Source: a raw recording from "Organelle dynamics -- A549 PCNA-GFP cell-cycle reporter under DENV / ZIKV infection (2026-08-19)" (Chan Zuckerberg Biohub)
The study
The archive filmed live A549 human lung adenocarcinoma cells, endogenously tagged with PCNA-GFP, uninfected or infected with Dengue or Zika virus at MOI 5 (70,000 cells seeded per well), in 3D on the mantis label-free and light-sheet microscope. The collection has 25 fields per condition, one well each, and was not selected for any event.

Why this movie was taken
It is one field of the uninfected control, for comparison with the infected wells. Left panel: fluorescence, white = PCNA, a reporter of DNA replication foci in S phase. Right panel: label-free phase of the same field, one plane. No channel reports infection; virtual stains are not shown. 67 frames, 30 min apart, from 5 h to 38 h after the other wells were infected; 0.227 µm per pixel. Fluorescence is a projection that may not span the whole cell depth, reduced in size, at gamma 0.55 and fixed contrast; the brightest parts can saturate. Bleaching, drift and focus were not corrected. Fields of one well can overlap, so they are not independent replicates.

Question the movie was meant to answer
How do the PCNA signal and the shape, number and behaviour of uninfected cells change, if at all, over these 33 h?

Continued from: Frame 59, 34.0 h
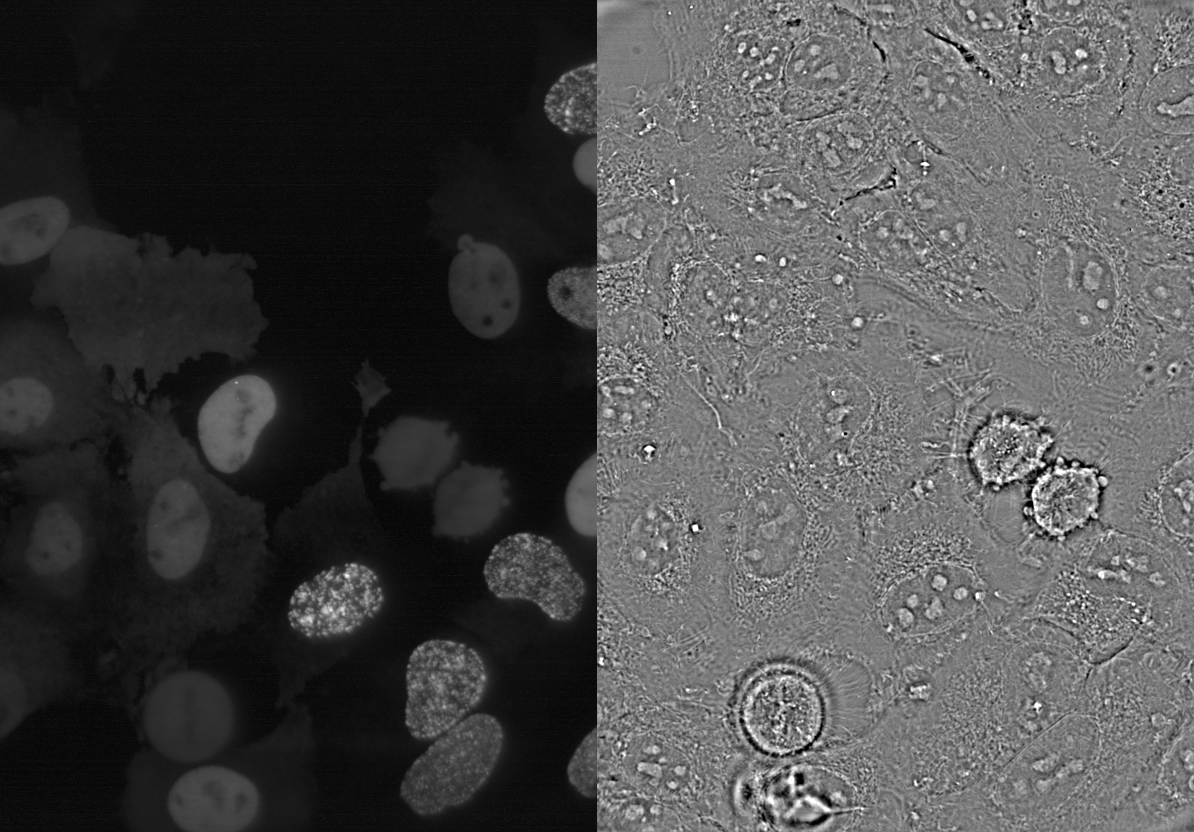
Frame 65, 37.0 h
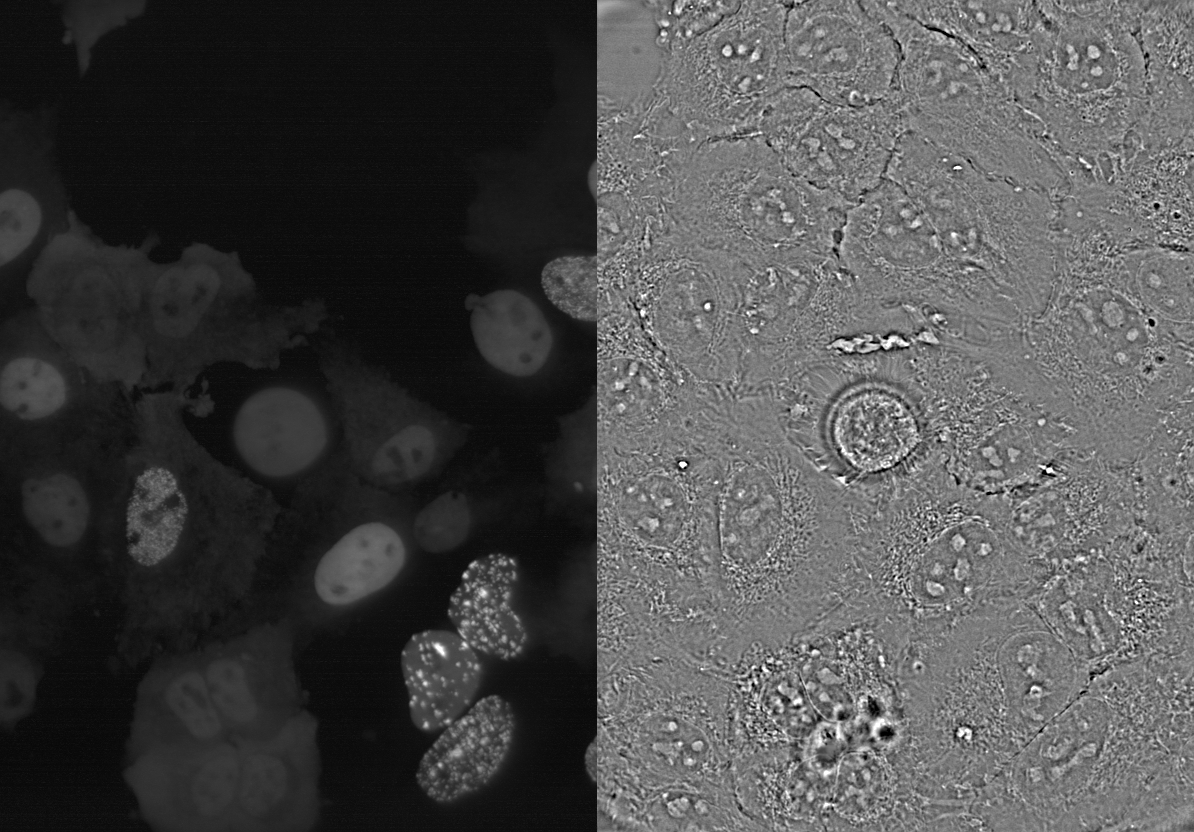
The second wave of mitosis is in full swing as later S-phase cells move into G2. The small lower-left sphere splits by 34.5 h. The right-edge nucleus loses its PCNA by 35.0 h and its cell then blebs, so G2 lasted about 6 h. The bottom cell is a sphere at 35.5 h and two cells at 36.0 h. The bean-shaped nucleus is intact at 36.5 h and a PCNA-filled sphere at 37.0 h, after about 3.5 h in G2.

The central-lower nucleus finishes S phase: dense clusters at 34.5 h leave a few dots at 35.0 h and almost none by 35.5 h. One lower-right nucleus reaches the few-dot stage by 37.0 h, ahead of two neighbours with coarse foci, so this end-stage is brief but not simultaneous.

The mid-left nucleus gains foci at 34.5–35.0 h. It is the granular daughter of the 13.5 h division, slow to refill its nucleus, so its G1 lasted about 21 h. The upper-left progeny show faint nuclei by 35.0–35.5 h, one clearly fuller by 36.0 h; a seam between them marks two cells, so cytokinesis succeeded.

Refractile, out-of-focus bodies lie over the dividing bottom cells. They came in from the lower edge and are probably fragments of a dead cell.

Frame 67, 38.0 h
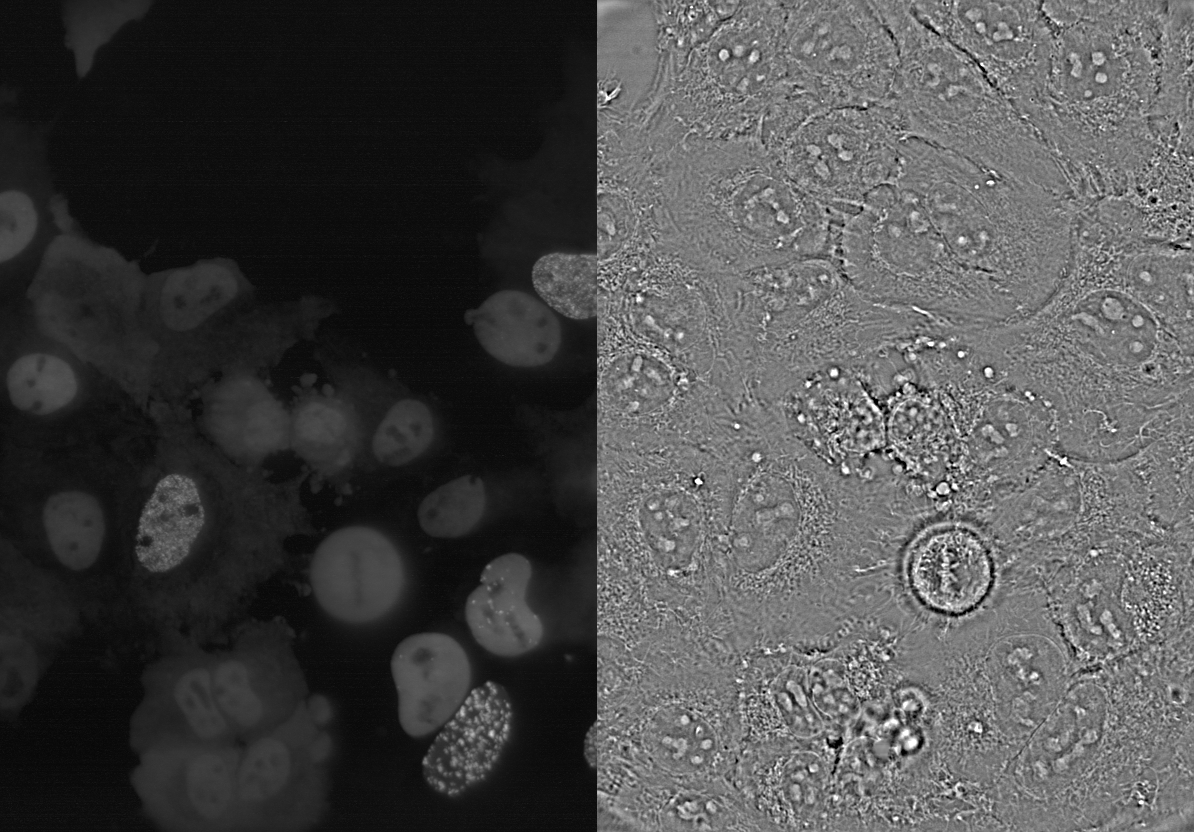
The system ends the movie still cycling, with S-phase exit, mitotic entry and division all happening within an hour. The bean-shaped nucleus's cell cleaves by 37.5 h, and by 38.0 h its daughters are blebbing, respreading and beginning to regather PCNA. The central-lower nucleus is intact at 37.5 h, but mottled, with fading nucleoli, probably prophase. By 38.0 h it is a sphere whose metaphase plate excludes PCNA, after about 2–2.5 h in G2.

Lower right, one indented nucleus loses its last large foci by 37.5 h. Its neighbour drops from many coarse clusters to tiny dots over brightened nucleoplasm half an hour later. These are the sisters that began together near 21 h, so S phase lasted about 16.5–17 h in both. The third nucleus, the mid-left one and one at the right edge still replicate.

Not every cell cycles. Both daughters of the upper division at 12.0 h, including the one with the nuclear bud, are still smooth 26 h later, far longer than most G1 phases here and possibly quiescent.

This uninfected baseline is therefore repeated, partly synchronous cycling with variable G1 and G2 and a few lagging cells, rather than progressive arrest.

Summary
These A549 cells run repeated division cycles in which PCNA moves between a soluble pool and replication forks. At 5.0 h, eight visible nuclei carried foci. All eight finished S phase by about 10 h, returning PCNA to a smooth, brighter nucleoplasm, and all eight entered mitosis by 13.0 h, after 2 to 6.5 h in G2. At mitosis, envelope breakdown spread PCNA through each rounded cell and condensed chromosomes excluded it. Daughters blebbed, flattened and reimported it.

From 12.5 h, G1 nuclei loaded PCNA again, some within half an hour. G1 was the most variable phase: about 3 h in one daughter, 8–10.5 h in several, 21 h in another, and at least 25 h in a nucleus that began replicating at 30.5 h. Twelve nuclei carried foci by 23 h. S phase lasted roughly 13–17.5 h in nuclei followed from entry to exit, ending in large clusters and then a few dots. Exits began near 28.0 h, and a second mitotic wave ran from 31 h to the end, with G2 again about 2 to 6 h. Synchrony was partial: at 38.0 h cells were replicating, in metaphase and respreading after division.

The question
The movie answers this partly. PCNA changes cyclically: focal at 5.0 h, smooth or dispersed at 11.0 h, focal again from 18.0 h, and mixed at 29.0 and 38.0 h. Shape follows the cycle, from flat interphase cells to rounded metaphase cells (11.0, 38.0 h) and blebbing daughters that respread. Divisions add cells and the layer fills gaps, but cells crossing the edges and PCNA-dark cells prevent an exact count. No tracked cell died, though probable dead-cell fragments drifted in from the lower edge near 33 h. There was no field-wide arrest, but both daughters of one division at 12.0 h stayed smooth for 26 h. Another field of this well, with roughly 8–19 nuclei, had cells in S phase at every hour, so the trough near 11 h is local. One field cannot show well-to-well variation or any viral effect, and total PCNA cannot be measured reliably without correction for bleaching and saturation.

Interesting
1. S phase ends abruptly. Many clusters become a few dots, often at the rim or nucleoli, within 0.5–1 h. The loss is clear; whether the last dots mark active forks or clamps not yet unloaded is unknown. Pulse EdU during imaging, and deplete ATAD5, a known PCNA unloader [PMC6546911].

2. Cycle timing is shared by some sisters, not all. The two indented nuclei divided at 10.5 h, entered S phase together by 21.0 h and left it at 37.5–38.0 h; the two long-smooth daughters also match. Yet the lower-middle and bottom sisters began S phase 1.5 h apart, and the knobbly pair, probably sisters, 3.5 h apart. In RPE-1 cells most sisters differ in G1 length [PMC5464964]. Track many lineages and compare sisters with unrelated neighbours, using a CDK2 reporter.

3. Nuclear rebuilding is uneven, and some cells lag. One daughter took 5–6 h to regain a distinct PCNA-rich nucleus and then 21 h to reach S phase. Another stayed multilobed, and a third kept a small nuclear bud from 20.0 h to 38.0 h without replicating. One mitosis may have left a binucleate cell. The delays are clear; missegregation, lamina defects or p21-dependent quiescence, known in TP53 wild-type A549 [PMC11876327], are guesses. Image H2B, lamin and an NLS import reporter, then stain for p21 and γH2AX.

